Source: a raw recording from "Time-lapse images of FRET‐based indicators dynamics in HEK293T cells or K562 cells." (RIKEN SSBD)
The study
Clustered protocadherins are cell-surface adhesion proteins involved in neuronal self-recognition. The authors put FRET donor or acceptor in the ectodomain to test protocadherin binding between cells. The collection compares original with optimized linkers, and matched with mismatched protocadherin pairs.

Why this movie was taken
It is one of several recordings of a matched pair with optimized linkers. Two separately transfected live HEK293T populations were mixed and imaged 24 h later. Both express a mouse γB2 chimera with EC2-EC3 from γA3, lacking the intracellular domain; one carries mTurquoise2 (donor) in EC1, the other Venus (acceptor) in EC5. Top, cyan: donor, 405 nm excitation. Bottom, yellow: acceptor excited directly at 515 nm, not a FRET channel. Both panels show the same 27.6 x 7.2 µm field, one confocal plane, 60 frames about 1.03 s apart (0 to 61.1 s). Between frames 10 (9.4 s) and 11 (10.5 s) a 515 nm pulse was aimed at an undrawn 2.8 µm circle, centred about 86% from the left and 42% from the top of each panel. Lightly smoothed and enlarged; fixed contrast per channel, no drift or fading correction.

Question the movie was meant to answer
How do acceptor and donor signals in the targeted circle, and elsewhere along the contact, compare before and after the pulse?

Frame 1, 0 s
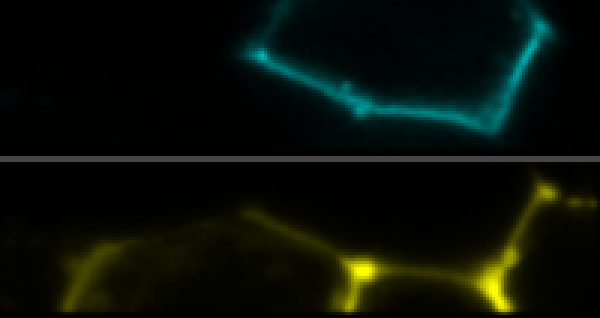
The donor cell is held against several Venus-expressing neighbours by a shared adhesive ectodomain. Clustered protocadherins are known to bind in trans as antiparallel dimers through EC1-EC4, with EC2-EC3 contributing strongly to specificity. Both populations carry the same chimera, so they should match. In that arrangement, mTurquoise2 in EC1 lies close to Venus in the partner's EC5, and an excited donor can pass energy to it instead of emitting. Destroying Venus with the 515 nm pulse should therefore brighten the donor, but only where the two were paired.

Before the pulse, mTurquoise2 outlines the lower border of one cell, while Venus follows the same border from the neighbours' side. The donor is stronger along this interface than on the membrane leaving its left corner, which fits trapping by trans binding, although membrane orientation could contribute. Venus is brightest where acceptor cells appear to meet each other beneath the donor cell, probably because two labelled membranes adjoin there and may also bind one another. The target lies on the steep right-hand contact, where both proteins are present; the contacts to its left are internal controls. Colocalization shows apposition within optical resolution, but not yet nanometre-scale binding.

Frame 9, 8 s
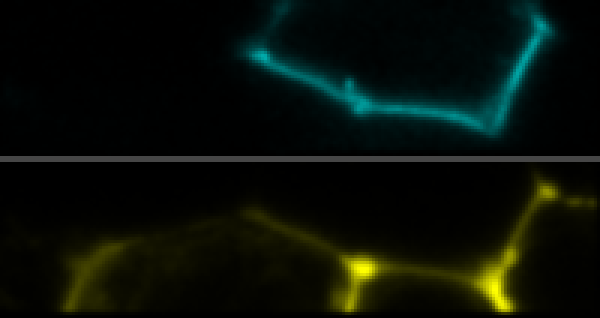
Both cell populations hold their adhesion steady through this pre-bleach interval. mTurquoise2 and Venus keep nearly the same distribution and brightness along the targeted right-hand contact and the control contacts to its left, with at most slight fading. Repeated imaging alone is therefore not noticeably unmasking the donor, so an abrupt, local donor rise after the pulse would stand out. A steady signal does not mean the proteins are fixed in place, because molecules could exchange at equal rates without changing the total. It also cannot yet reveal how much donor emission is being quenched.

The one visible movement is in the donor cell's membrane. Above the junction between two acceptor cells, a small mTurquoise2-labelled knob becomes a slightly longer spike pointing into the donor cell. It is probably a membrane fold or an invagination being reshaped by the cortex. Venus shows no clear matching spike, so there is no evidence that acceptor membrane is being drawn in with it. It lies well away from the target.

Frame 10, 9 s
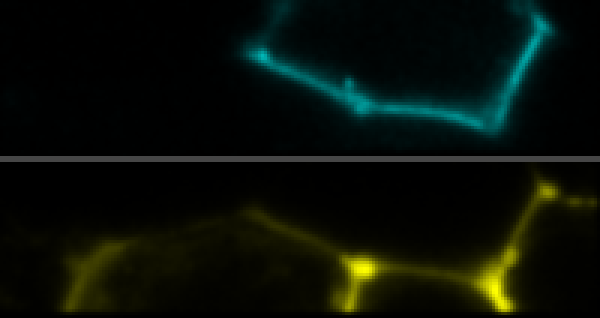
The contact has not visibly changed over this last second before the pulse. mTurquoise2 and Venus keep their distribution along both the targeted right-hand contact and the control contacts, and the small donor-membrane spike persists without clear growth. This makes the frame a good immediate reference: an abrupt donor rise in the next one, confined to the target, would be hard to blame on cell movement or gradual remodelling.

One feature of the resting pattern needs care. At the donor cell's lower right corner, mTurquoise2 is dimmer than along the adjoining contacts, just where Venus is strong. Stronger quenching by abundant acceptor could cause this, but so could fewer donor molecules where the membranes bend apart, with Venus bright simply because acceptor membranes meet there. The corner lies just below the targeted circle, so the pulse will not test it directly.

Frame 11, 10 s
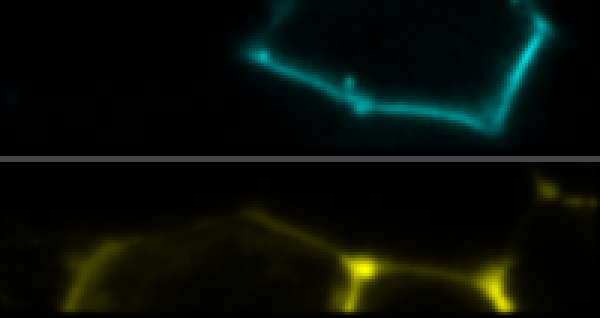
The 515 nm pulse has destroyed most of the Venus along the right-hand contact, and the donor there has been unmasked. Within one frame the target loses about 85% of its Venus signal and gains nearly a quarter in mTurquoise2, while the membrane keeps its shape.

Stray light makes the experiment graded. The upper corner, just outside the circle, loses about half its Venus and its donor rises roughly 10%, and the stretch just above the lower corner behaves similarly. The lower corner and the nearest part of the adjoining contact lose about a fifth of their Venus, with no clear donor change. The far left contact barely changes in either signal, so a focus shift or general brightening is unlikely.

This is the result expected if excited mTurquoise2 had been passing energy to Venus. Because each cell carries only one fluorophore, that transfer must cross between cells, supporting trans pairing of EC1 with the partner's EC5. Binding itself probably persists, since bleaching removes the acceptor's absorption rather than the protein. Cyan proteins can brighten 10-15% under yellow-excitation light alone, and bleached yellow proteins may become donor-like (PMC3072413). However, two mismatched recordings from this collection lose as much Venus without a clear donor rise, so these artefacts probably contribute little.

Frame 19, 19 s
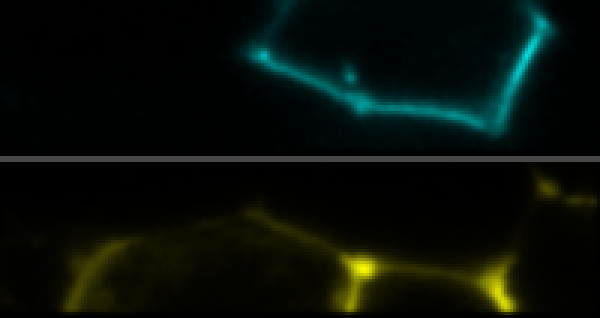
The bleached contact holds its new state for the next nine seconds. mTurquoise2 stays bright along the right-hand contact, and Venus recovers only about a twentieth of what it lost, mostly near the edge beside the lower corner, where bright acceptor membrane remains. Freely diffusing membrane proteins would probably have refilled much of a patch this size, so most acceptors here are exchanging slowly. This also makes stray bleaching light a better explanation than rapid exchange for the dim upper corner.

The cause of the slow exchange is open. These chimeras lack the intracellular domain, so their own cytoplasmic tails cannot be anchoring them, and a related γB4 without that domain builds ordered arrays between cells (PMC11830823). Yet in two mismatched recordings from this collection Venus refills about as poorly, so trans binding need not be the restraint; cis assembly or scarce mobile acceptor could suffice. The sustained donor rise fits donors left beside dark acceptors, but cannot show that individual pairs remain bound.

Away from the target, the donor-membrane spike becomes a compact spot separated from the contact by a dim gap, then fades. It may be an endocytic vesicle pinching off, or a tubule whose neck left focus. No Venus spot accompanies it.

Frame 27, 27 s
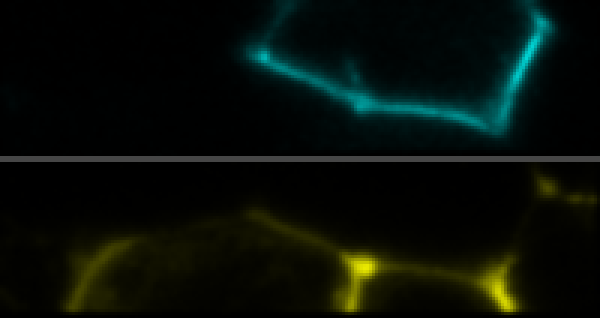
The bleached contact still behaves as a nearly closed population of molecules, about 17 s after the pulse. Venus remains almost absent along it. The slight refilling at the edge beside the lower corner has levelled off instead of advancing as a front, and mTurquoise2 stays brighter there than along the control contacts. The two persist together, as expected if unmasking lasts as long as fresh acceptors are not replacing bleached ones. Slow exchange alone does not identify what holds the molecules: trans binding, cis assembly and a limited supply of mobile Venus nearby would all look like this.

The donor-membrane spot now looks less like a vesicle that pinched off, as I suggested earlier. It dims and lengthens, and by 27 s a faint strand again reaches the contact. A thin fold or tubule tilting through the focal plane explains this better than scission, though a vesicle lying close to the membrane is not excluded. Venus still shows no matching structure, so there is no sign of acceptor membrane being taken up.

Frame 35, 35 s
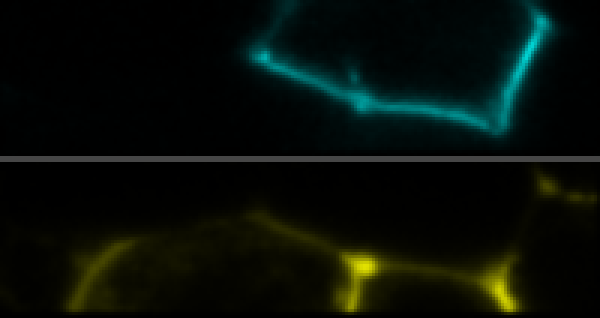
About 25 s after the pulse, the bleached contact still has not exchanged its dark acceptors for fresh ones. mTurquoise2 remains bright along it, and Venus stays barely detectable beside the strong acceptor membrane at the lower corner. The donor dims toward that corner, where intact Venus remains. Continued quenching could explain this, but the corner was already dim before the pulse, so lower donor density is still possible. The lasting contrast with the control contacts fits slow turnover of the adhesive population, although it cannot show how long any one pair stays bound.

The donor membrane just above the lower corner becomes narrower and more sharply bowed, probably as the contact settles or tilts to stand more upright in the focal plane. That could change local brightness, but it occurs long after the abrupt donor rise and so cannot explain it.

The donor-membrane strand shortens to a small knob close to the contact, again without matching Venus. This reversibility favours a flexing fold or tubule over a completed endocytic event.

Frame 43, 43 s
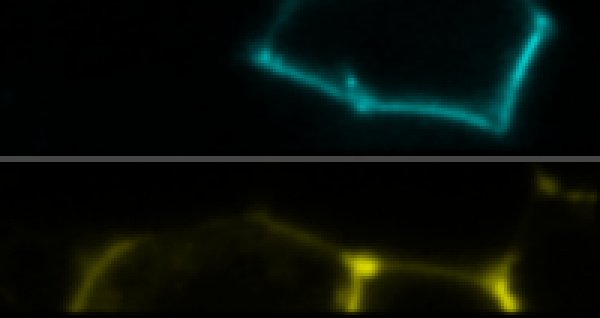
The bleached contact is still not exchanging most of its dark acceptors about 33 s after the pulse. Venus remains barely detectable between the two corners, and mTurquoise2 stays brighter there than along the control contacts, which hold their earlier pattern. Intact acceptor membrane persists right beside the gap at the lower corner, so the lack of refilling continues to favour slow turnover over free diffusion. It does not show whether trans binding, cis assembly or something else slows the molecules.

The donor membrane above the junction between the two acceptor cells changes more quickly. Its knob stays faint until about 40 s, then brightens into a compact spot over the next two to three seconds, still joined to the contact. This is probably a fold or tubule swinging back into the focal plane or bunching up. Donors there may also be less quenched, since Venus shows no matching structure, but a local gain in membrane would look the same. The spot lies outside the target, so it does not affect the bleaching comparison.

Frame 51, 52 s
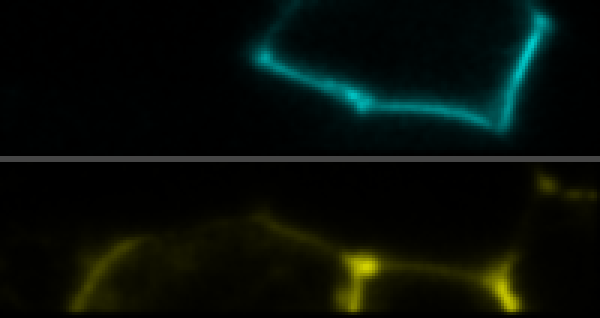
The donor cell's fold above the junction between the two acceptor cells appears to be collapsing back onto the contact. Its tip sharpens into a bright spot until about 47 s. Within roughly a second it then drops against the contact as a short patch, which thins and shifts toward the junction, leaving only a slight bright swelling there at 52 s. A flexible fold or tubule lying down and sliding along the membrane fits this best, perhaps under cortical tension. A tethered vesicle docking or fusing is also possible, because one focal plane cannot show whether the spot had a continuous neck. Venus again shows no matching change, so this remodelling seems confined to the donor membrane.

The bleached contact is unchanged about 42 s after the pulse. Venus remains barely detectable beside the bright lower corner, and mTurquoise2 stays brighter than along the controls. The adhesive population is therefore still turning over slowly while membrane nearby reshapes within seconds.

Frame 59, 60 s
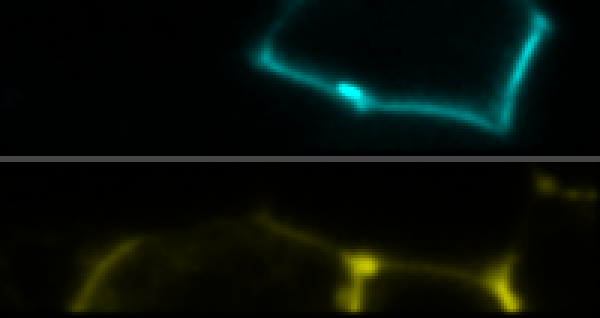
The donor cell's fold has not been absorbed into the contact, as my "collapse" at 52 s implied. From 53 s mTurquoise2 gathers again just left of the junction between the two acceptor cells. It becomes a bright spot by 55 s, stretches along the contact, separates into two peaks at 57 s, then draws together by 59-60 s. Fusion of a vesicle, with its donors spreading into the membrane, now looks less likely. A ruffled fold or tubule lying against the contact and shifting through focus fits better, though one or two tethered vesicles remain possible. Venus shows no matching loss or gain, so local acceptor destruction cannot explain this brightening. Extra donor membrane, perhaps less quenched where it is unpaired, probably does.

The bleached contact still holds its state about 50 s after the pulse: Venus barely returns, and mTurquoise2 stays brighter than along the smooth control contacts. Lasting donor unmasking beside missing acceptor supports trans pairing with slow exchange across the population, without revealing individual bond lifetimes.

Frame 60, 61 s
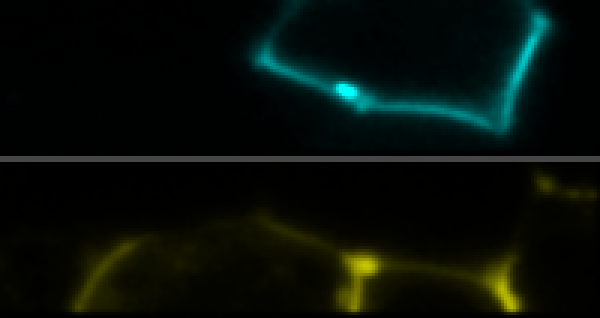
The adhesive contact ends the recording as the pulse left it, with no real change over this last second. About 51 s after bleaching, Venus is still barely detectable along the right-hand contact, despite bright acceptor membrane at its lower corner, and mTurquoise2 remains brighter there than along the smooth control contacts, having kept its full gain of about a quarter. The donor fold near the acceptor-cell junction only becomes slightly more compact, within its usual flicker, and Venus there does not change.

The full sequence therefore answers the question: local acceptor loss came with an immediate, lasting donor gain, while the controls did not show that paired change. This supports energy transfer between cells across matched protocadherins, in a population that exchanges slowly for reasons still open. In two mismatched recordings from this collection, Venus was lost to a similar extent without a clear donor rise, so the signal does appear to depend on matching. Venus also refilled poorly in those, so slow exchange is not itself a sign of trans binding. The movie does not give the fraction of molecules bound or the lifetime of a bond.

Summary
Clustered protocadherins join cells by binding their ectodomains across the gap. Here one cell carries mTurquoise2 in EC1 and its neighbours carry Venus in EC5, so antiparallel pairing should let an excited donor pass energy to the acceptor opposite. From 0 to 9.4 s the contacts kept both signals nearly steady. The 515 nm pulse then removed about 85% of the Venus signal in the target, and by 10.5 s mTurquoise2 there was nearly a quarter brighter. The contact itself kept its shape, as expected if donors lost their energy acceptor while the adhesion stayed intact. Until 61 s Venus recovered only about a tenth of its loss, even allowing for fading, and the donor stayed bright, although strong acceptor membrane bordered the lower corner. The molecules therefore exchange slowly, for reasons this movie cannot settle. Meanwhile a small donor-membrane fold near the junction of two acceptor cells extended, faded and re-formed within seconds, ending as a very bright spot against the contact.

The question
The movie answers clearly for direction and place. Comparing 9.4 with 10.5 s, Venus falls sharply and mTurquoise2 rises in the target; frames at 27, 52 and 61 s show both changes lasting. Bleaching was not perfectly confined, and the response is graded. The upper corner and the stretch above the lower corner lose about half their Venus and gain roughly 10% in donor. The lower corner and adjoining contact lose about 10-20% of their Venus with no clear donor change, and the far left contact shows no abrupt change in either. The donor spot near the acceptor junction brightens much later, without matching Venus loss, so it is a separate event. Three other matched recordings also show an immediate donor rise, of about 14-18%. Two mismatched ones lose similar Venus without a clear rise, which argues against Venus photoproducts or direct donor photoactivation as the main cause. The result supports matching-dependent energy transfer between cells, but does not give the fraction bound.

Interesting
1. Venus barely refills for about 51 s. The contact may hold a slowly exchanging lattice, since γB4 lacking its intracellular domain forms ordered arrays between cells (PMC11830823). I am confident of slow refilling, but not of its cause: the two mismatched recordings refill about as poorly, so trans binding may not be needed. Bleach contact and free membrane alike, with cis- or trans-binding mutants, and measure recovery.

2. The donor-membrane fold flickers, splits into two peaks and ends as a bright spot without matching Venus. It could be a ruffle, tubule or tethered vesicle, perhaps holding unpaired, less quenched donor. I am confident it is dynamic, but unsure of its identity. Use fast z-stacks with a membrane dye, donor lifetime imaging, and actin or dynamin inhibition.

3. The donor is dim at the lower right corner, where Venus is strong, and stays dim even when stray light removes nearly a fifth of that Venus. Acceptors binding each other there might exclude the donor, or plentiful remaining acceptor might quench it. Confidence is low, because membrane geometry could explain it. Bleach that corner's Venus fully: donor recovery would indicate quenching, and lifetime imaging would separate quenching from low density.

